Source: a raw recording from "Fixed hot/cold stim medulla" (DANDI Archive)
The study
The authors image live larval zebrafish by two-photon microscopy while the water flowing past them is warmed and cooled, to ask how neurons of the medulla represent hot and cold stimuli. Planes through the hindbrain were recorded one after another, each during its own run of the same temperature sequence.

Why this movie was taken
It is one plane (index 1) of fish 94, 5 days post fertilisation, nac -/-; Elavl3-H2B:GCaMP6s, aimed at the medulla; neighbouring regions may be in the field. The indicator sits in neuronal nuclei: each small spot is a nucleus, brighter when its neuron is active. One grey panel, 0.893 µm pixels, 171 frames of 6.3 s averages (0-1068 s), so fast events are blurred. Approximate temperatures: 25 °C at start; cooling to 19 (32-81 s); back to 25 by 107 s; warming in steps to 33 (140-217 s); cooling to 19 (321-421 s); 25 by 542 s; 31.5 (629-665 s); cooling to 25.6 (738-813 s) and 19 (870-926 s); 28 by 1010 s; 25 by 1054 s; 28.7 at the end. Lightly smoothed, fixed contrast, no motion or bleaching correction; focus can drift.

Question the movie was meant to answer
Does nuclear calcium signal in this plane change with water temperature, and if so in which cells and when?

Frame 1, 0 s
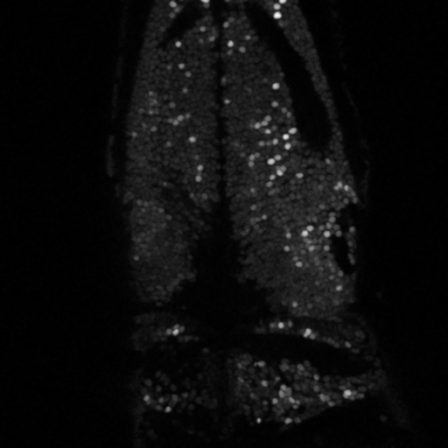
This is the hindbrain of a living 5-day-old zebrafish. Tightly packed neuronal nuclei fill two halves separated by a cell-poor midline. The tissue probably tapers caudally toward the spinal cord, while the midline widens at the other end into what is likely the fourth ventricle. Beyond the ventricle, a thin curved band of nuclei and a looser, brighter cell field are probably cerebellum and neighbouring rostral tissue. The elongated nucleus-free strip along one flank is probably neuropil, where axons and dendrites meet.

In other larval zebrafish work, trigeminal sensory neurons carry water temperature into the hindbrain, where some neurons follow temperature level and others its change, and the output shapes swimming. Here, cooling and warming will test which neurons respond to each. Firing lets calcium into the cell and nucleus, brightening H2B-GCaMP6s, which reports spiking with a lag of seconds.

At 25 °C, before the first cooling, most neurons sit at a dim baseline, while scattered cells are bright, notably clusters in one half of the medulla. These may be spontaneously active, but strong expression would look the same. The left–right difference may reflect a tilted plane, so no cell can yet be called temperature-responsive.

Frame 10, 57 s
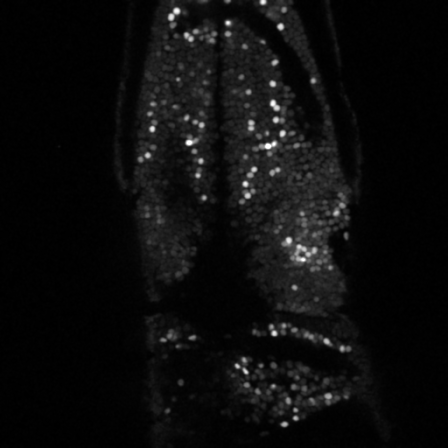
Cooling toward 19 °C coincides with rising nuclear calcium in a compact group of neurons in the rostrolateral hindbrain, on one side of the fourth ventricle. Some of these nuclei were already moderately bright at 25 °C, but a tight cluster stands out after cooling begins and is strongest now. Several medullary neurons beside the neuropil strip and parts of the probable cerebellar band also brighten, while at least one lateral medullary cell, bright before cooling, dims. This would fit cold-driven excitation with some suppression, probably relayed from trigeminal afferents, although movement-related or spontaneous activity could look the same.

The bright cells along both sides of the midline are a different case. They appeared before cooling, when the tissue shifted and brought different nuclei into focus, so they cannot be read as cold responses. Their presence in both halves supports the earlier suspicion that the left–right difference partly reflected the imaging plane. Slight drift continues, so rewarming must show whether the cluster truly follows temperature.

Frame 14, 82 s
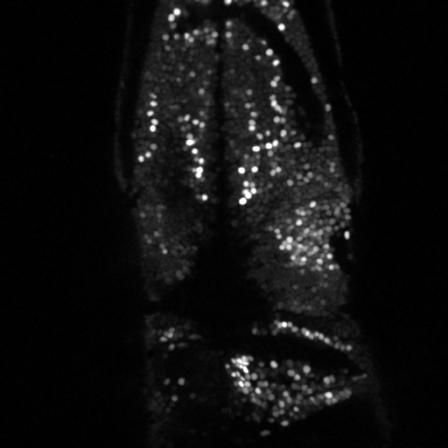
As the water nears 19 °C, nuclear calcium appears to rise in a wider set of neurons, so the rostrolateral group no longer looks like one compact cluster. Between about 69 and 82 s, many neighbours extending caudally and toward the ear-side edge brighten, while some of the first bright nuclei fade. Recruitment of higher-threshold cells as cooling deepens, with adaptation of the early ones, would explain this.

Neurons in the columns flanking the midline also brighten in both halves, some steadily from 63 s, as does a dense group at the medial edge of the probable cerebellar or rostral field. Such gradual, bilateral change would suit a shared cold-driven or motor-related input.

Focus drift is a serious rival, because the mosaic of dim nuclei also changes by 75–82 s and isolated cells in the quiet rostral hindbrain disappear. Neurons along the curved band peak at different times and places, so they do not simply track temperature.

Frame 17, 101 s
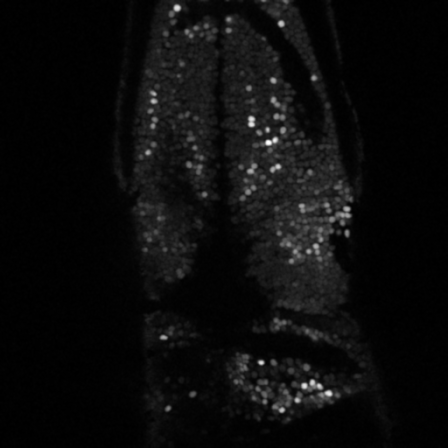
Many neurons that became active during cooling are falling back as the water rewarms toward 25 °C. Nuclear calcium drops stepwise over about 20 s in the columns flanking the midline, in much of the rostrolateral group, along the curved band and at the medial edge of the rostral field. Many column nuclei can be followed in place as they fade, so reduced firing, followed by slow calcium clearance and indicator decay, explains this better than focus alone. The columns are thus better cold-driven candidates than the 57 s note allowed, although drive by ongoing cooling or by movement could also end now.

The decline is not uniform. A pair of medullary neurons beside the midline column brightens by 94 s, while two more lateral neighbours stay bright. Several cells at the ear-side edge and in the lateral rostral field also rise, and may respond to warming. However, the tissue is still shifting and many dim nuclei have sharpened, so some could have moved into focus.

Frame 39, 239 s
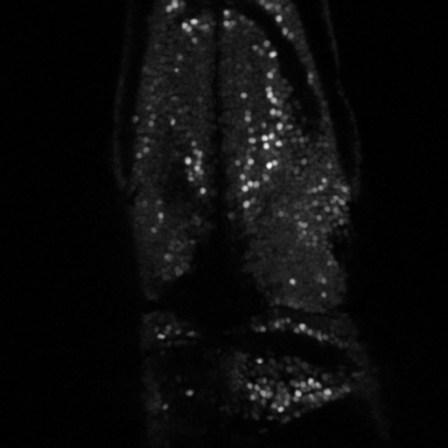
Warming toward 33 °C coincides with renewed activity in the medullary columns on both sides of the midline. They are mostly dim at 126–144 s, bright by 170 s, when the water is above 29 °C, and somewhat fuller at 214–239 s, including along the neuropil edge. The tissue shifted before 170 s and again, more sharply, at 201–207 s, so focus may explain part of both rises. In the brighter half many nuclei can still be followed from 188 s, and more brighten than dim. Sustained heat-driven firing would fit, although slow indicator decay could prolong a response to the warming itself.

The 101 s reading of these columns as cold-driven candidates was too narrow: they may respond to both directions of change, mix hot and cold cells, or follow swimming or arousal.

Much of the rostrolateral group, by contrast, remains far dimmer than during cooling, supporting a cold preference. An ear-side cluster lights up briefly at 220–232 s, just after the last warming step, and is a candidate for a transient warming response. The pair brightening at 101 s fades before warming resumes, so it was no sustained warm response.

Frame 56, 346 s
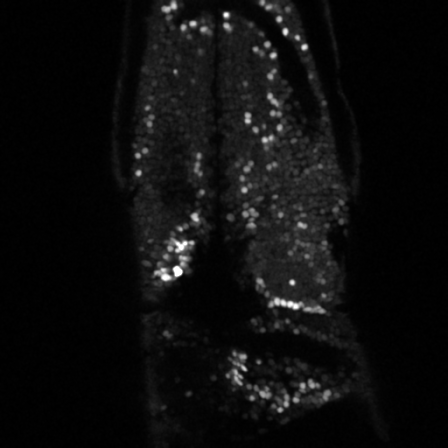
Early cooling from warmth coincides with a steep, coordinated rise in nuclear calcium, while the water is still near 29 °C. That suits neurons sensing falling temperature better than neurons waiting for absolute cold. The response is strongest in a cluster beside the fourth ventricle, in a single-file row at the rostral hindbrain margin of the opposite half, and at the medial edge of the rostral field, which also brightened during the first cooling. The first two groups strengthen modestly as the water eases from 33 to about 32 °C, perhaps partly through refocusing, then surge between 327 and 346 s. An isolated bright neuron near the row barely changes, so focus alone is unlikely, though swimming or arousal could also recruit these groups together.

Several medullary column nuclei stay bright until 327 s, too long after warming for indicator decay alone, suggesting sustained, perhaps heat-related, firing. Some then dim as cooling starts, while neurons nearer the ventricle brighten, so the columns probably mix response types.

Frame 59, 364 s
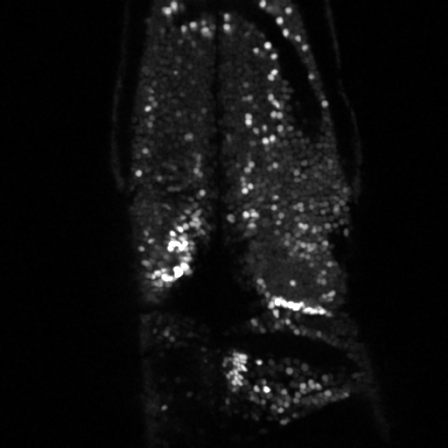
Nuclear calcium keeps climbing as cooling continues, and the response spreads from the early cells into their neighbours. With the water probably falling through the upper twenties, the cluster beside the fourth ventricle fills in along its ventricular edge and toward the midline, while the rostral-margin row and the medial edge of the rostral field brighten step by step. Sustained drive while temperature falls, with later recruitment of higher-threshold cells, would fit. Slow nuclear calcium and indicator kinetics could also make a brief burst look like a ramp, but hardly the new recruits.

In the opposite half, scattered neurons in the lateral rostral hindbrain rise more weakly. Meanwhile several lateral medullary nuclei and part of one midline column fade, though many column cells in the other half stay bright, supporting mixed response types. Loss of heat drive could explain the fading, but dim nuclei are appearing in the neighbouring neuropil-like zone of the same half, so focus drift remains a rival there.

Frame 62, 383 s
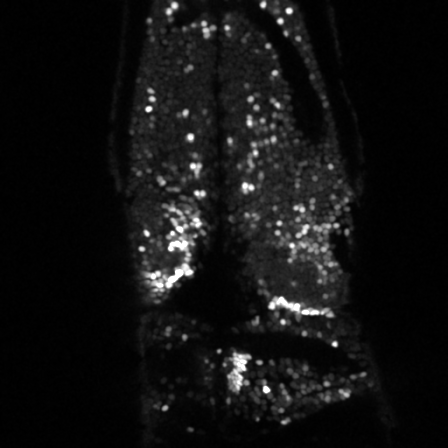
Cold-related activity is now bilateral: the lateral rostral hindbrain, which responded only weakly in the half opposite the ventricular cluster, fills in progressively as many neighbouring neurons gain nuclear calcium. The cluster itself spreads caudally and toward the ear-side edge. With the water probably near the mid-twenties, recruitment of neurons with lower temperature thresholds, or accumulating drive from continued cooling, would explain this second wave. The rostral-margin row and medial rostral group stay bright, but near-saturated signal could hide a further rise.

The medullary columns diverge more clearly. In the half containing the cluster, column neurons brighten stepwise. In the other half, one column group brightens while its rostral neighbours fade, and many neurons along the neuropil edge dim. Loss of heat drive alongside growing cold drive would fit, supporting mixed response types.

The isolated neuron near the row, used at 346 s as a focus reference, now fades, and the dim mosaic is shifting too, so some recruits may be drifting into the plane.

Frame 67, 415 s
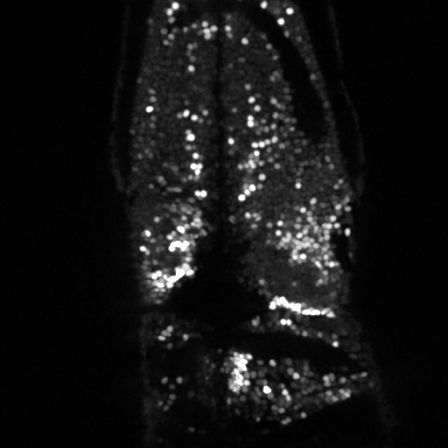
As the water nears 19 °C, activity keeps spreading into neurons that were quiet when cooling began. The lateral rostral hindbrain opposite the ventricular cluster gains nuclear calcium at almost every step, until its scattered bright cells form a dense patch. Column neurons in both medullary halves also brighten, with several neighbours joining between 396 and 408 s. This late, sustained rise suits cells driven by low temperature itself, or by accumulated cold input, rather than by the onset of cooling.

The caudal part of the ventricular cluster instead fades from about 396 s while its rostral core stays near saturation, so the caudal spread noted at 383 s was transient. Those neurons probably adapt or prefer intermediate temperatures.

Focus drift remains a rival: beside the midline, one nucleus of a bright pair fades as an adjacent one appears within about 12 s. Drift alone poorly explains the patch's gradual filling, though arousal or swimming could contribute.

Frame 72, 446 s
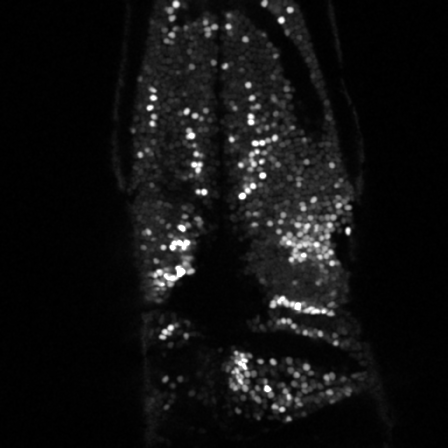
Cooling has ended, the water is steady near 19 °C, and the cold-related groups begin to part company. The dense lateral patch opposite the ventricular cluster fills in a little more until about 427 s and then keeps most of its nuclear calcium, and most medullary column neurons also stay bright. About 25 s after cooling stops, this favours drive by cold itself, or a slowly fading network state, over drive by falling temperature alone.

The ventricular core, rostral-margin row and medial rostral group remain bright but have started to decline, losing roughly a quarter to a third of their rise by 446 s although the temperature hardly changes. Near-saturated signal may hide a larger drop. Adaptation, or loss of a drive carried by falling temperature, would fit, which supports the 346 s reading of the core and row as sensing change.

Scattered neurons caudal and lateral to the ventricular core fade further. Meanwhile a file of lateral medullary neurons brightens cell by cell in the same half, possibly a late cold response. Focus drift complicates both, because around 433 s a bright pair in the probable cerebellar band gives way to a row of other nuclei.

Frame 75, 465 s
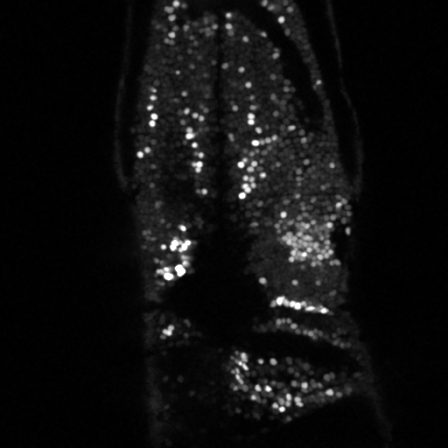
The ventricular core and rostral-margin row are running down although the water stays near 19 °C. About 45 s after cooling ended, each keeps only about half the signal it gained during the ramp: the core has shrunk to a few intense nuclei and the row dims along its length. With temperature steady, loss of cold cannot explain this. Adaptation, or withdrawal of a drive carried by falling temperature, followed by slow calcium clearance, would fit.

The medial rostral group falls further, to little more than a third of its rise. The dense lateral patch is more persistent, keeping about two thirds although its caudal fringe dims, and many column neurons also hold up. Cold itself, or a self-sustaining network state, suits these cells better. A pair of lateral medullary neurons brightens, as does a lone cell at the ventricle's edge, without any temperature change to explain them.

Focus drift may contribute, because isolated rostral cells vanish while dim medullary nuclei appear. The lateral file noted at 446 s now changes unevenly, its caudal members fading, so a coherent late response looks less secure.

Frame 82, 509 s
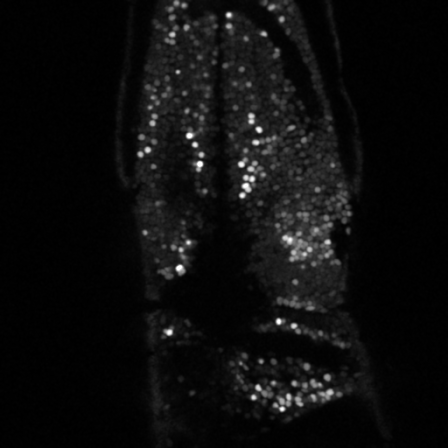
The ventricular core, rostral-margin row and medial edge of the rostral field collapse before the water has begun to rewarm. It is held near 19 °C until about 501 s, yet by 490 s the core and row keep only about a quarter of the signal they gained on cooling, and the medial edge still less. One or two nuclei at the core's rostral edge stay bright. The row's nuclei remain visible in place as they dim, so falling spike rate followed by slow calcium clearance fits better than focus drift.

These groups surged during cooling while the water was still above 25 °C, and fade in steady cold. They probably signal falling temperature, or adapt to cooling within about a minute, rather than reporting cold itself, though waning arousal could add to the decline.

The dense lateral patch fades less, keeping about half its rise at the end of the hold, and many column neurons stay bright, suggesting slower adaptation or different drive. A few curved-band neurons brighten from 471–490 s and stay so. They rise before rewarming starts, so warming cannot be the trigger, and some drift continues.

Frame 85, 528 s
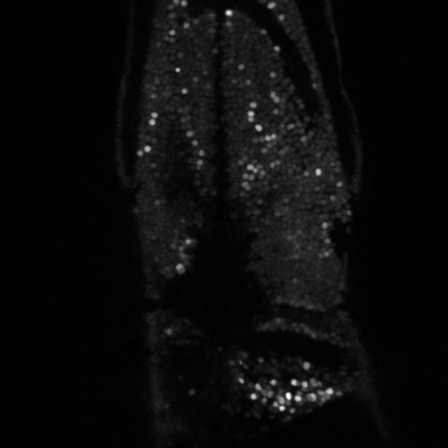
The activity that outlasted the ventricular core is now switching off too, within about 25 s of the start of rewarming and while the water is still only 20–22.5 °C. The dense lateral patch weakens from 515 s and is almost silent by 528 s, while medullary columns fade in both halves: gradually from 509 s on the patch's side, mainly after 521 s on the other. The column chains stay recognisable as they dim, so withdrawal of drive followed by calcium clearance fits well. The patch was already filling at 23–24 °C during cooling, so absolute temperature alone does not set its activity: rising temperature may cut its drive, or adaptation may have shifted its threshold. The patch blurs during a small tissue shift around 521 s, so focus may contribute there. Much of the rostral field stays bright, arguing against a global loss of signal.

The columns were also mostly dim near 25 °C at 126–144 s, before brightening with heat, so as a population they may be quietest at intermediate temperatures.

The curved-band neurons flagged at 509 s fade once warming begins, so they are not warming responses. One lateral medullary neuron is newly bright at 528 s, but a single frame cannot separate warming, spontaneous activity or drift.

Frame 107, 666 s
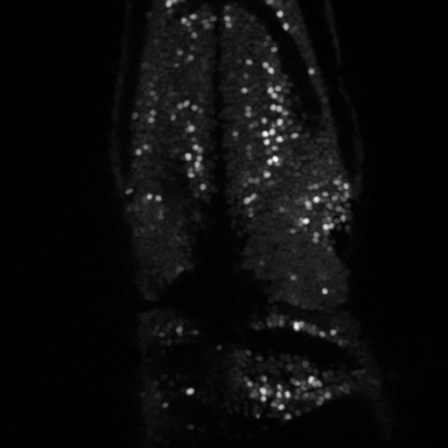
Many medullary neurons become active again while the water is probably still held near 25 °C. The columns in both halves dim further to about 553 s, recover from 572 s and are clearly brighter by 597–622 s, with many nuclei followable in place, so focus alone is a poor explanation. This weakens the 528 s idea that the columns are quietest at intermediate temperatures: recovery from preceding cold, spontaneous network activity or swimming could recruit them without heat. Neurons in the curved band also brighten by 553 s, while the last nuclei of the ventricular core fade, completing its shutdown.

Warming toward 31.5 °C then coincides with strong activity in a more lateral file of medullary neurons and in an ear-side cluster by 666 s. Heat-driven firing would fit, as ear-side cells also recovered near 33 °C. However, the tissue shifts between 641 and 666 s, replacing much of the nuclear mosaic, as also happened during the first heating. Thermal expansion or movement may be bringing a different layer of neurons into the plane, so these are only candidates.

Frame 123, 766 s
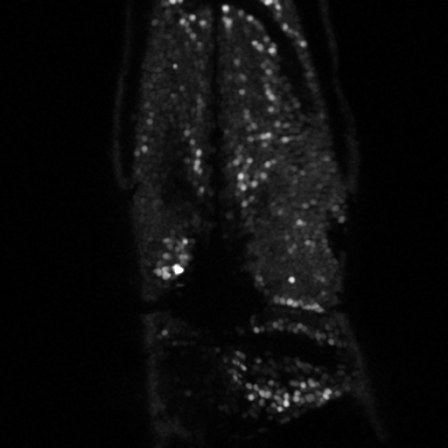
The new cooling ramp reactivates the neurons that surged in the previous one. Beside the fourth ventricle, the core is only faintly visible at 735 s, has one bright spot by 748 s and is intensely active by 766 s. The rostral-margin row in the opposite half follows, faint at 748 s and clear at 766 s. The water has probably fallen only to about 29 °C, still warmer than the 25 °C start, so falling temperature, rather than absolute cold, is the likelier trigger. Focus drift had begun to reveal the core's nuclei and blurs the tissue at 766 s, but the isolated neuron near the row stays visible, and the same pairing has now recurred. Arousal or swimming remains possible.

The ear-side cluster fades by 685–697 s, before cooling, so the 666 s heat-driven reading fits at most a transient warming response. The lateral medullary file lasts longer, then wanes from about 716 s as medial neurons nearer the ventricle strengthen; drift could contribute to that exchange.

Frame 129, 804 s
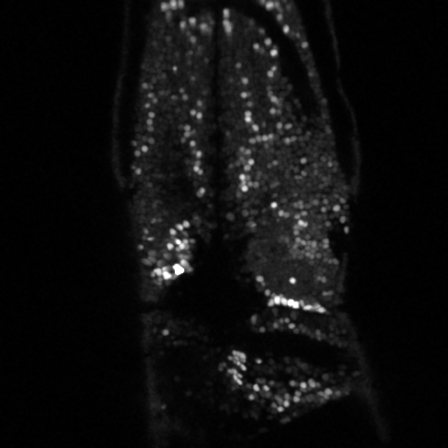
Continued cooling is recruiting the neighbours of the early cold-responsive cells, in much the same order as on the previous ramp. As the water falls to roughly 26 °C, activity spreads from the ventricular core caudally along the ventricle's edge and toward the ear side. The rostral-margin row and the medial rostral field strengthen from about 785 s, while the isolated neuron near the row stays steady, so drift alone is unlikely. Drive from falling temperature that builds over tens of seconds would fit, though swimming or arousal could recur too.

The lateral patch opposite the core also begins to fill, still weakly, reaching about the level it had near the same 26 °C on the previous ramp. That agrees with the 415 s suggestion that low temperature itself, or cooling input accumulating with it, drives the patch, although nearby dim nuclei sharpen as well.

Medullary columns in both halves and a lateral medullary file beside the core's half brighten from 785–792 s. Before that, drift exchanged some column nuclei, so only this later, in-place rise is good evidence of recruitment.

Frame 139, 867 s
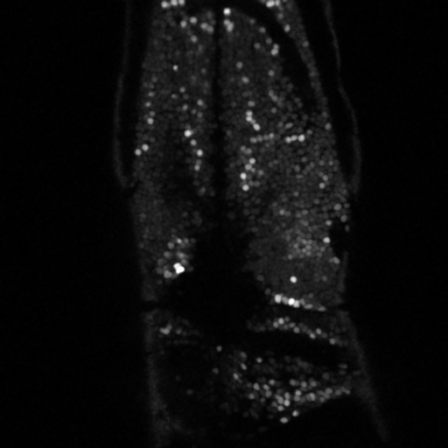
Holding the water near 25 °C lets the cold-related response run down, which strengthens the case for drive by falling temperature. Cooling stops at about 813 s, and the ventricular core and rostral-margin row are still near saturation at 823 s. The core's caudal arm then fades from 836 s, and the row and the core itself shrink mainly after 848 s, leaving one intense spot and a few row nuclei by 867 s. The isolated neuron near the row stays steady, so drift alone is unlikely. Adaptation, slow calcium clearance or waning arousal would fit. After the previous ramp the core and row likewise fell to half their peak about 45–50 s after cooling ended, although the water was then near 19 °C. The run-down therefore follows the end of cooling, not a particular temperature.

The lateral patch never fills densely, and many column neurons dim, though some persist. The medial rostral field fades from 836 s, but the curved band and rostral mosaic change by 848 s, so drift contributes there. Two or three lateral medullary neurons brighten late, without any temperature change to explain them.

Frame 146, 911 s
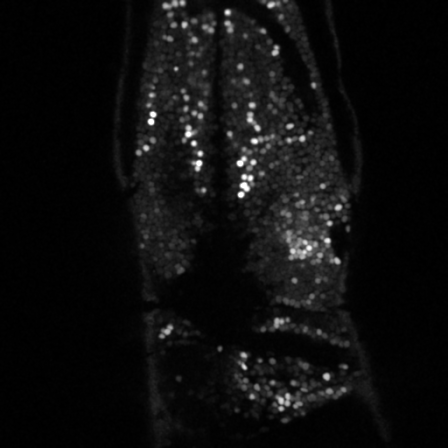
The renewed cooling separates two populations. The ventricular core and rostral-margin row keep losing nuclear calcium and are nearly silent by 892 s, although the water is falling again, to about 20–21 °C by 911 s. Many of their nuclei remain faintly visible in place, so reduced firing is likelier than drift. Falling temperature alone is therefore not enough to drive them. They were also quiet during the first cooling from 25 °C, though a different layer may then have lain in the plane. They may signal a drop from warmth, or still be adapted from the previous ramp.

The lateral patch does the opposite, rising by 880 s and filling densely by 892–911 s, while column neurons in both medullary halves strengthen together mainly from 892 s. The patch fills fully only on cooling below about 25 °C, here and on the earlier ramps. Thresholded cold input would fit, although arousal could contribute. The isolated reference neuron dims from 898 s and some column nuclei exchange, so mild drift persists.

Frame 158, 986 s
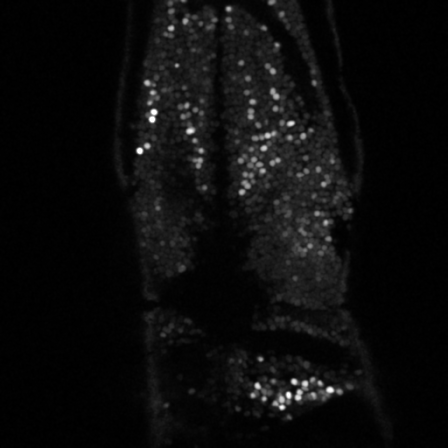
The lateral patch switches off almost as soon as rewarming begins. It stays dense at 936 s, just after cooling ends, weakens modestly through 961 s in steady cold, then loses most of its nuclear calcium between 974 and 986 s, when the water has risen only from about 19 to 21 °C. It also fell silent within about 25 s of the start of the slower previous rewarming, at a similar temperature. Because it was already filling at 22–23 °C during this cooling, cold alone does not set its activity; rising temperature probably withdraws its drive, and calcium clearance adds lag.

The medial edge of the rostral field surges at 924–936 s, near 19 °C, then fades by 967–974 s, mostly while the water is still held cold, so it probably adapts or follows falling temperature. Because the ventricular core and rostral-margin row stay silent, this edge is not simply part of their group. The midline columns dim too, earlier in the core's half and mainly after 974 s in the other.

The lateral medullary file in the core's half stays bright, while more rostral-field neurons brighten from 949 s. That rise begins about 20 s before rewarming, so warming cannot have triggered it. The tissue shifts and scattered nuclei sharpen in the patch-side medulla by 986 s, so drift may contribute.

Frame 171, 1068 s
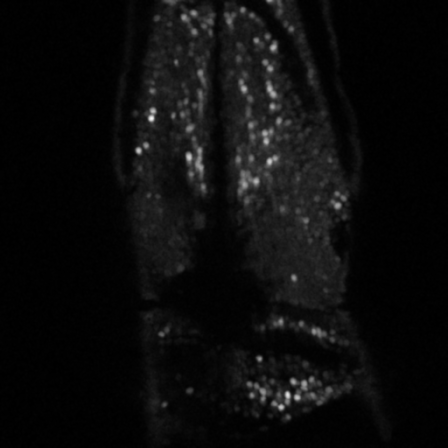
Medullary columns in both halves dim by 999-1011 s as the water warms to about 28 °C, then brighten again by 1030-1043 s as it cools. Cooling-driven firing would fit, but much of the 986 s arrangement of medullary nuclei returns at 1043 s after a different mosaic appeared, so a reversible, perhaps temperature-linked focus shift is an equally good explanation. The lateral medullary file fades near the warm peak and partly returns on cooling, which argues against a sustained warming response.

The ventricular core and rostral-margin row stay silent during this short drop from about 28 to 25 °C. If their nuclei are in the plane, not every drop from warmth drives them: they may need a larger or warmer-starting drop, or still be adapted.

Curved-band neurons brighten from about 1030 s and are strongest at 1068 s, during rapid rewarming. At that point medullary nuclei smear lengthwhise while the rostral field stays sharper, probably because a tail movement pulled the hindbrain, so final brightening is not secure evidence of heat responses.

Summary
In larval zebrafish, trigeminal afferents are known to carry water temperature into the hindbrain, where neurons can encode its level or its change. Here nuclear calcium rose and fell in groups with different timing. A lateral rostral hindbrain region brightened during the first cooling (57–82 s). Its dense patch filled again late in the second cooling (383–415 s) and during the final cooling below 25 °C (880–936 s). It kept about half its rise through the holds near 19 °C, then shut off within about 25 s of the start of rewarming, at only 19–22.5 °C.

A core beside the fourth ventricle and a rostral-margin row in the opposite half surged early in cooling from warmth (327–346 s, 748–766 s), while the water was still near 29 °C. They recruited neighbours, then ran down once cooling stopped, losing half their signal within about 45–50 s whether the water was held near 19 °C or near 25 °C. The medial edge of the rostral field rose with every large cooling and also faded during the holds. Medullary columns became active during warming, cooling and even near 25 °C, so they probably mix response types or follow swimming or arousal. Repeated tissue shifts changed which nuclei lay in the plane.

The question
Partly. Nuclear calcium very probably changes with cooling, because distinct groups repeat their timing. The core and row respond early to large drops from warmth (346, 766 s), fade in steady temperature (446–509, 836–880 s), are silent by 892 s despite renewed cooling, and stay silent in the brief final drop. The lateral patch responds mainly below 25 °C (383–502, 892–971 s) and stops as rewarming starts (515–528, 974–986 s). Another larva given nearly the same sequence shows the same patch, core and row, although there the core and row faded less during the holds.

Heat responses remain unproven: columns brightened near 33 °C (214–239 s) or 31.5 °C (666 s), and an ear-side cluster flashed briefly at 220–232 and 666 s, but tissue shifts accompanied both warmings, and columns also brightened without heat (597–622 s). Focus drift, unmeasured swimming and few repeats prevent confident cell-by-cell assignment.

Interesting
1. The core and row ignored cooling from about 25 to 19 °C, both in the first cooling and in the last, yet responded to cooling from about 32 °C. They may detect a drop from warmth; adaptation could explain only the last case, and focus may contribute to the first. In another larva they were also nearly silent in the first cooling but stayed active in the last. Confidence in the silence here is moderate; confidence in the cause is low. Cooling ramps with varied starting temperature, size, rate and rest interval, in random order, would separate these.

2. The patch was active at 22–24 °C while the water cooled but silent at the same temperature while it warmed, so it reads neither temperature nor time alone. Cold drive that is cut off by warming, or slow adaptation, would explain this. Confidence in the difference is moderate to high, since it recurred and indicator lag would hide it rather than create it. Matched temperature steps reached from above and below would test it.

3. The core lies in one half and the row and patch in the other. A tilted plane probably cuts paired populations at different depths, and another larva showed the patch in both halves, although true lateralisation of the core is possible. Confidence is low. Volumetric imaging of several fish, registered to a brain atlas, would test this and help identify the cells.

4. Midline columns brightened together in both halves under opposite temperature changes and near 25 °C. They may carry a shared motor or arousal signal. Confidence is low to moderate, since drift exchanged some nuclei. Tail or fictive-swim recording during drift-corrected imaging, with constant-temperature controls, would test it.

